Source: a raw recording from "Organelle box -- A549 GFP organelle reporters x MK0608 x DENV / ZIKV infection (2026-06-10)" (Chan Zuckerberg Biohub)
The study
Live A549 human lung adenocarcinoma cells carrying a GFP organelle marker and an mCherry virus reporter are filmed with or without dengue or Zika virus, and with MK-0608 (an inhibitor of viral genome replication) or its solvent DMSO. With this marker, the listed conditions are uninfected and dengue-infected, each with drug or DMSO.

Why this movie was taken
It is one field of many in a systematic collection comparing these arms, not chosen for what it shows. Well D3: dengue virus plus MK-0608, 30 µM. Top left, GFP-G3BP1 (stress granule marker; maximum projection that may not span the cells' whole depth); top right, label-free phase, one plane; bottom left, mCherry pAL40 dengue sensor; bottom right, merge (GFP green, mCherry magenta). From general knowledge, not the record, such sensors sit in the endoplasmic reticulum and move into the nucleus when cut by the viral protease. Four frames, at 0, 6, 12 and 18 h after the first; filming began a few hours after virus addition, dose not given. 0.352 µm per pixel; gamma 0.7, fixed contrast, bright parts can saturate; no bleaching, drift or focus correction. Cells can move, divide or detach unseen between frames.

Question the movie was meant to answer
In virus-exposed, drug-treated cells, do the location and brightness of the sensor, the G3BP1 pattern or the cells themselves change over 18 h, and if so, when and in which cells?

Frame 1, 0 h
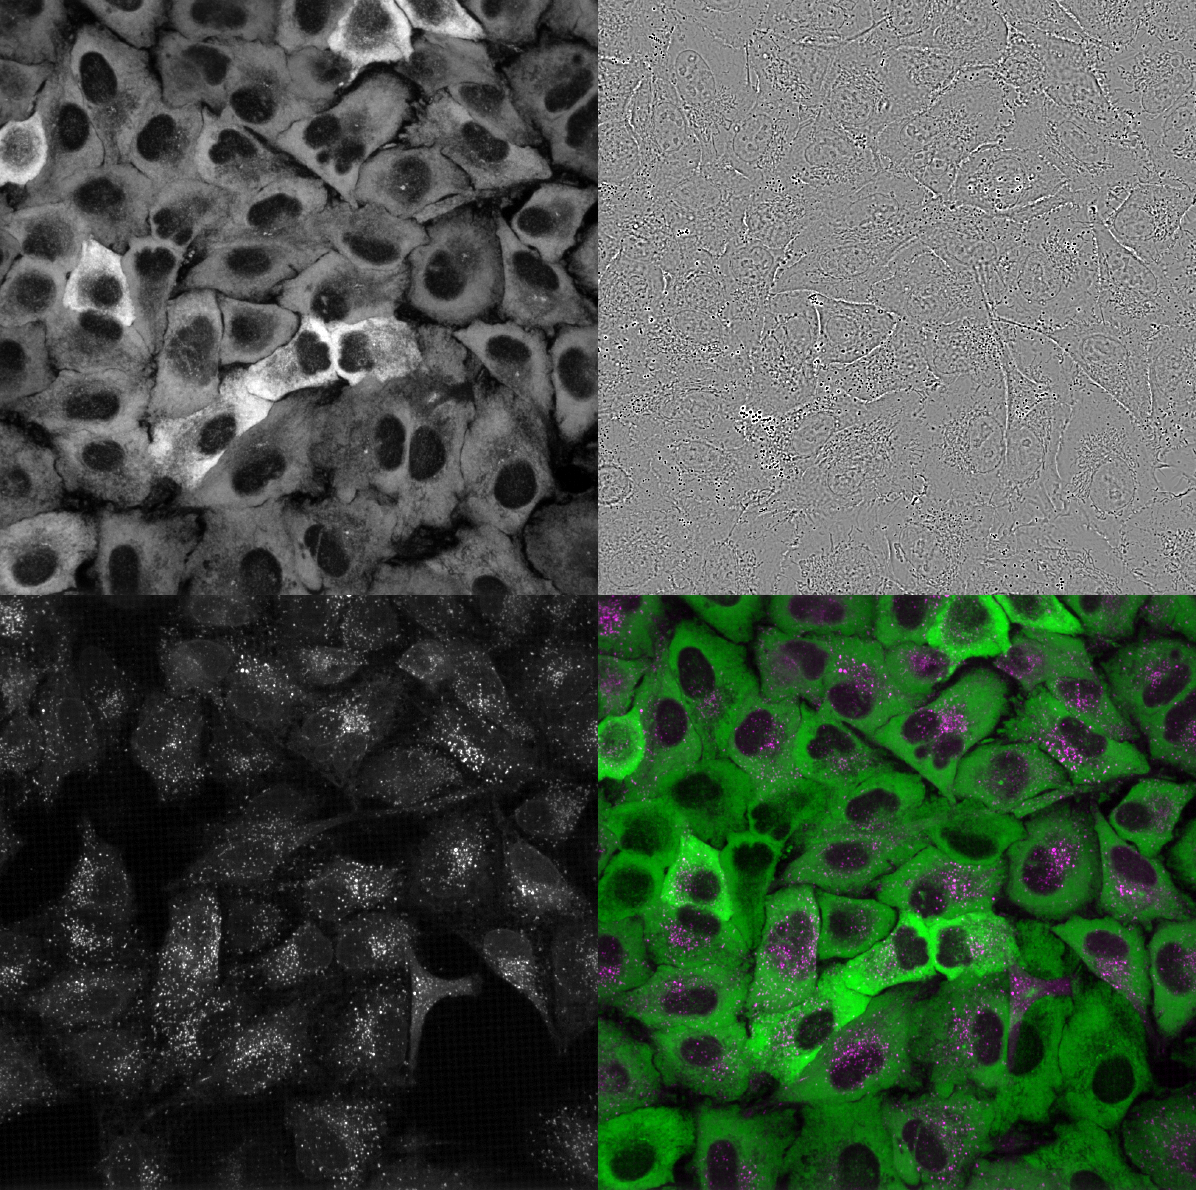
These A549 cells form a nearly confluent epithelial sheet, each a potential dengue host. After entry, the viral RNA is translated at the ER into a polyprotein that the viral protease helps cut, and the viral polymerase then copies the genome. MK-0608, a nucleoside analogue, should stop that copying, leaving only the incoming genomes to supply protease. The experiment asks whether this is too little to cut the sensor and send mCherry into nuclei. G3BP1 reports a second response: when translation initiation stalls, it condenses with untranslated mRNA into stress granules, which flaviviruses often suppress in other work.

A few hours after virus addition, the cells look unstressed. G3BP1 is spread through the cytoplasm and excluded from nuclei, with only occasional small specks and no cell filled with granules. A few much brighter cells probably just express more of it. The sensor lies in cytoplasmic puncta, often clustered beside the nucleus, over a faint haze; no nucleus clearly stands out as filled. The puncta may be lysosomes, where mCherry resists degradation, or sensor aggregates. Several cells carry almost no sensor and cannot report protease. Lobed nuclei in some cells cannot be tied to virus from one frame, and absent nuclear sensor does not show which cells took up virus.

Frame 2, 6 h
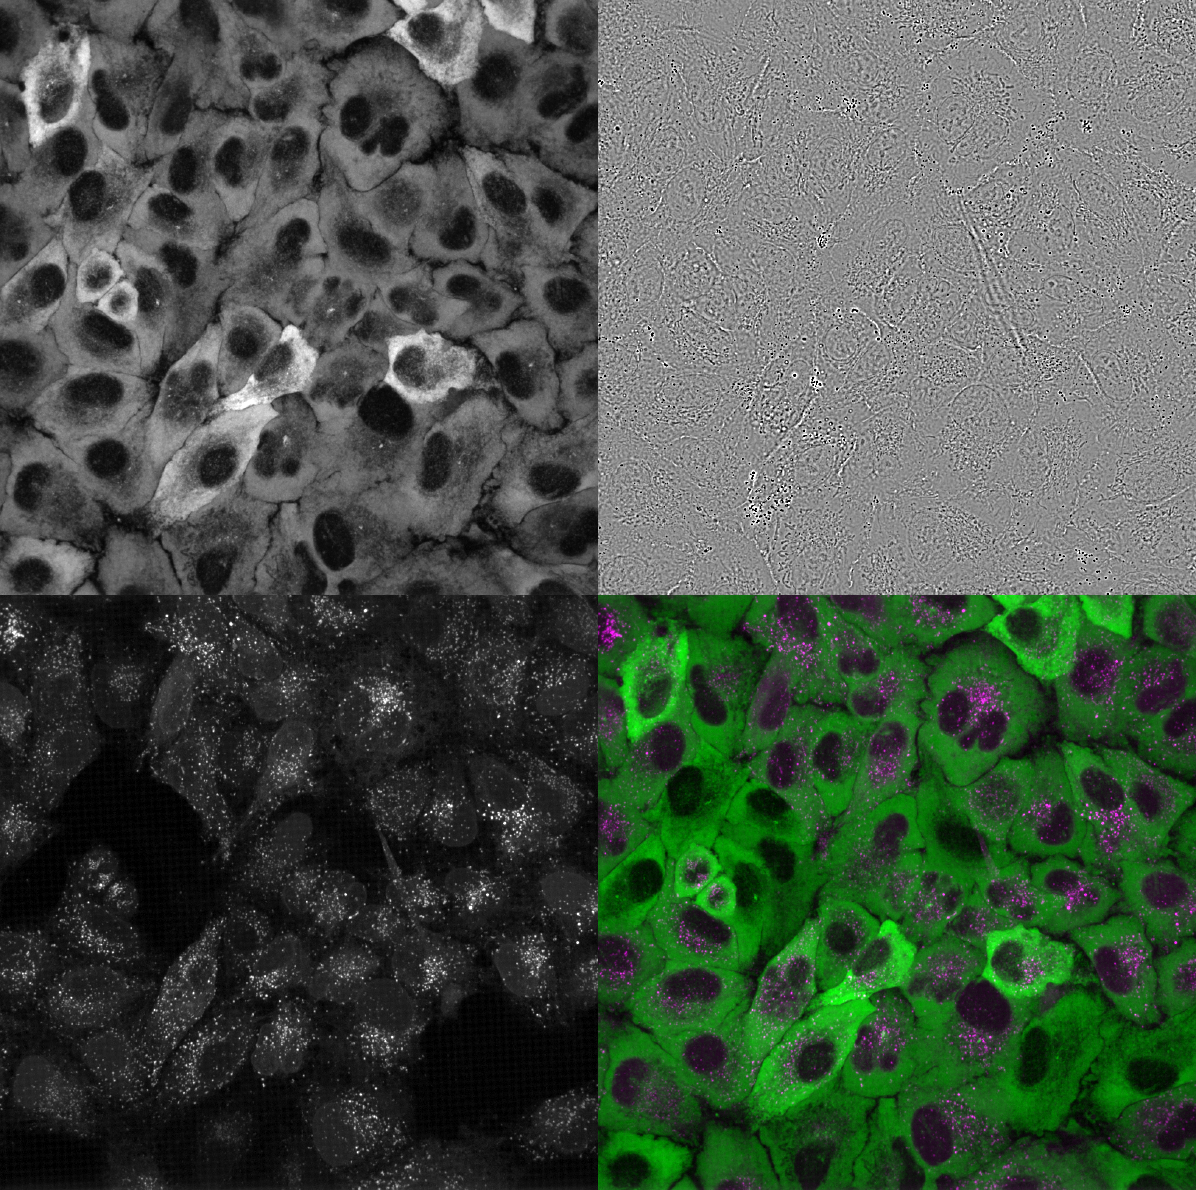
The monolayer keeps growing and rearranging, with no sign of a spreading stress response. Where one G3BP1-bright cell sat at 0 h, two small, rounded bright cells now touch, each with its own nucleus and sensor puncta. They are probably its newly divided daughters, though the division itself was not caught. The bright neighbours that touched at 0 h seem to have moved apart, so these cells remain motile. G3BP1 stays diffuse with a few isolated specks, which argues against widespread stress granule assembly at this moment but could miss a brief episode.

Most sensor is still in cytoplasmic puncta. Several nuclei show as smooth, faint mCherry ovals, slightly clearer than before, but none is strongly filled. About one in six sensor-carrying cells has clearly more mCherry in the nucleus than around it, barely above the roughly one in ten seen in uninfected fields, so most of this is background and any viral cleavage is only beginning. In an infected field without the drug, more than half of such nuclei are already filled at this time. MK-0608 is therefore probably holding protease down, as expected if most protease comes from newly copied genomes.

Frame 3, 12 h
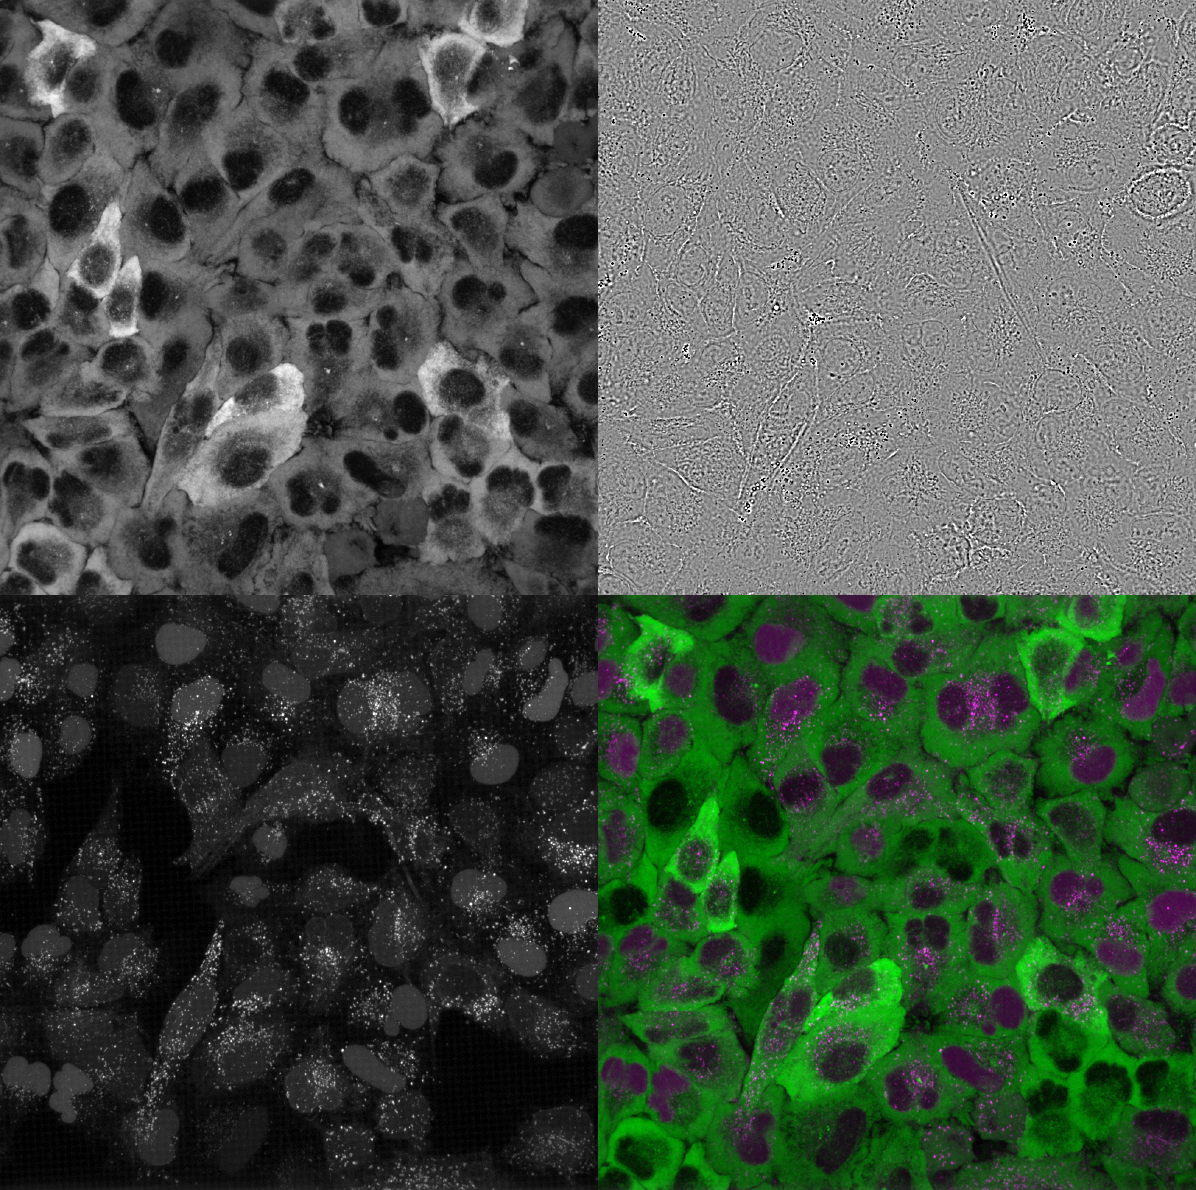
Sensor is now accumulating in the nuclei of many cells: roughly six in ten of those that carry it have filled nuclei. Smooth mCherry fills whole nuclei while the surrounding cytoplasm stays dimmer between puncta. Free mCherry would probably spread through both compartments, so this favours a released, nucleus-targeted fragment. Uninfected fields, with or without the drug, show no such filling at this time, so viral protease is the likely cutter, made from incoming genomes or from replication the drug did not fully stop. An infected field without the drug already has over nine in ten nuclei filled, so treated cells lag. The response is uneven: a spindle-shaped cell holds about as much sensor haze in its cytoplasm as in its nucleus, and some others have scarcely changed.

G3BP1 remains diffuse with rare specks, so nuclear sensor appears without lasting stress granules. The two small bright cells have spread and elongated, supporting their origin as daughters.

Lobed or multi-part nuclei look more common, in sensor-filled and sensor-poor cells alike. Uninfected, untreated cells show them too, so neither virus nor drug is needed. About four cells with dim, even G3BP1 have no nuclear shadow but a small dark central patch, and some are rounded. They are probably in mitosis, their chromosomes excluding G3BP1, since uninfected fields contain similar cells with clear chromosome plates.

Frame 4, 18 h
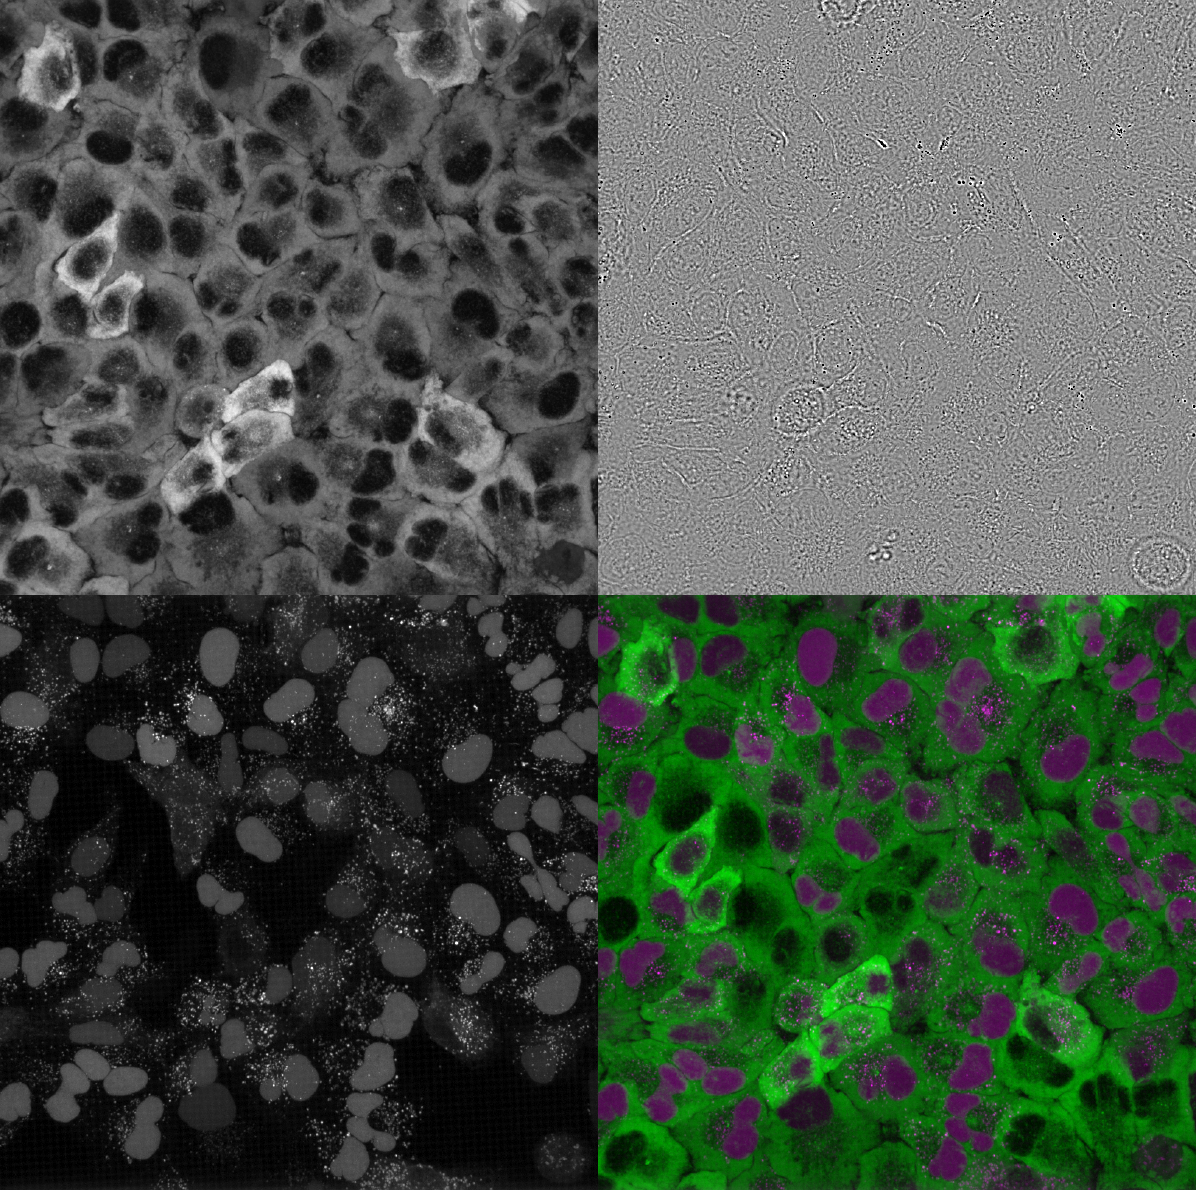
Released sensor now dominates: in more than eight in ten cells that carry it, mCherry fills the nucleus, while the cytoplasmic haze seen at 12 h has largely faded and puncta remain. Cleavage has probably outpaced sensor synthesis. Uninfected fields, treated or not, still show no filling, so this broad shift points to viral protease in most cells. Under 30 µM MK-0608 that implies high virus input, incomplete block, or both; reported half-maximal doses for dengue and related flaviviruses are 5 to 15 µM (PMC4862633). The drug has delayed the shift, because an infected field without it was further along at 12 h. Nuclei differ widely in brightness, and a triangular cell still holds sensor across its cytoplasm, so responses remain uneven.

G3BP1 is still diffuse with scattered specks, although untreated infected cells now carry many bright granules. Protease can thus act widely without lasting granules, but treated cells may simply be at an earlier stage.

Three smaller G3BP1-bright cells replace the neighbouring pair, probably because one divided. Beside them, a rounded, puncta-rich cell may be the former spindle cell. Its sensor sits in separate nuclear lobes, so its nuclear envelope seems intact; it may be dying or rounding for another reason. Another rounded cell, with no nuclear shadow, is probably in mitosis. Multi-lobed nuclei persist, including in sensor-poor cells, but the sheet stays continuous, without widespread death.

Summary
The sensor in these dengue-exposed A549 cells should stay in the cytoplasm, probably at the ER, until viral protease cuts it and frees mCherry to enter the nucleus. MK-0608 should limit protease by stopping genome copying.

At 0 h the sensor is mainly in cytoplasmic puncta and a faint haze. Among cells that carry it, filled nuclei rise from about 1 in 6 at 6 h, close to the uninfected level, to nearly 6 in 10 at 12 h and over 8 in 10 at 18 h, when the haze has largely faded. Release therefore appears to build up until it outpaces new synthesis, while the puncta persist. Some cells lag or carry too little sensor to report.

G3BP1 stays diffuse with occasional specks, showing no lasting stress granule response in these snapshots. The sheet remains continuous and becomes more crowded. Probable daughter cells at 6 h spread by 12 h, and several cells at 12 h look mitotic, so proliferation seems to continue. Lobed nuclei seem to become more common, and one rounded cell at 18 h may be dying.

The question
The movie largely answers the question. Sensor location clearly changes: nuclear signal is doubtful at 6 h, definite in many cells at 12 h and present in most sensor-carrying cells at 18 h. Nuclear mCherry brightens as cytoplasmic haze fades. G3BP1 shows no sustained change in pattern, although short-lived granules could be missed. Nuclear shape and cell crowding seem to change, without widespread death.

Uninfected fields with drug or DMSO show no nuclear filling over 18 h, so release depends on infection and probably on viral protease. An infected DMSO field has over half its sensor-carrying nuclei filled at 6 h and over nine in ten at 12 h. MK-0608 therefore seems to delay release by about 6 h and to lower it, without preventing it. Other fields of the same well agree. One well per arm cannot show how repeatable the delay is, and incoming genomes and incompletely blocked replication remain unseparated as sources of protease.

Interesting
1. Infected DMSO cells form many bright G3BP1 granules by 18 h, but these drug-treated cells do not, although most have cut sensor; another field of the treated well shows a few granule-bearing cells. Granules might need abundant copied viral RNA, or might simply follow nuclear sensor by several hours and be delayed too. The difference is clear, its cause a guess. Film drug-treated cells beyond 18 h, comparing granules and double-stranded RNA at matched nuclear sensor levels.

2. Lobed or multi-part nuclei appear more frequent by 12–18 h, including in sensor-poor cells. Uninfected DMSO cells show them too, so neither virus nor drug is required; crowding or faulty division could contribute. The increase is a visual judgement. Image DNA and lamin every few minutes in all four arms and score divisions.

3. Puncta persist while the haze gives way to nuclear signal, suggesting a sensor pool that protease cannot reach, or mCherry surviving in lysosomes. Uninfected cells have similar puncta, so they are not made by the virus; identity is a guess. Co-stain for ER and lysosomes, photoconvert a tagged sensor to follow old molecules, and compare with a cleavage-resistant sensor.

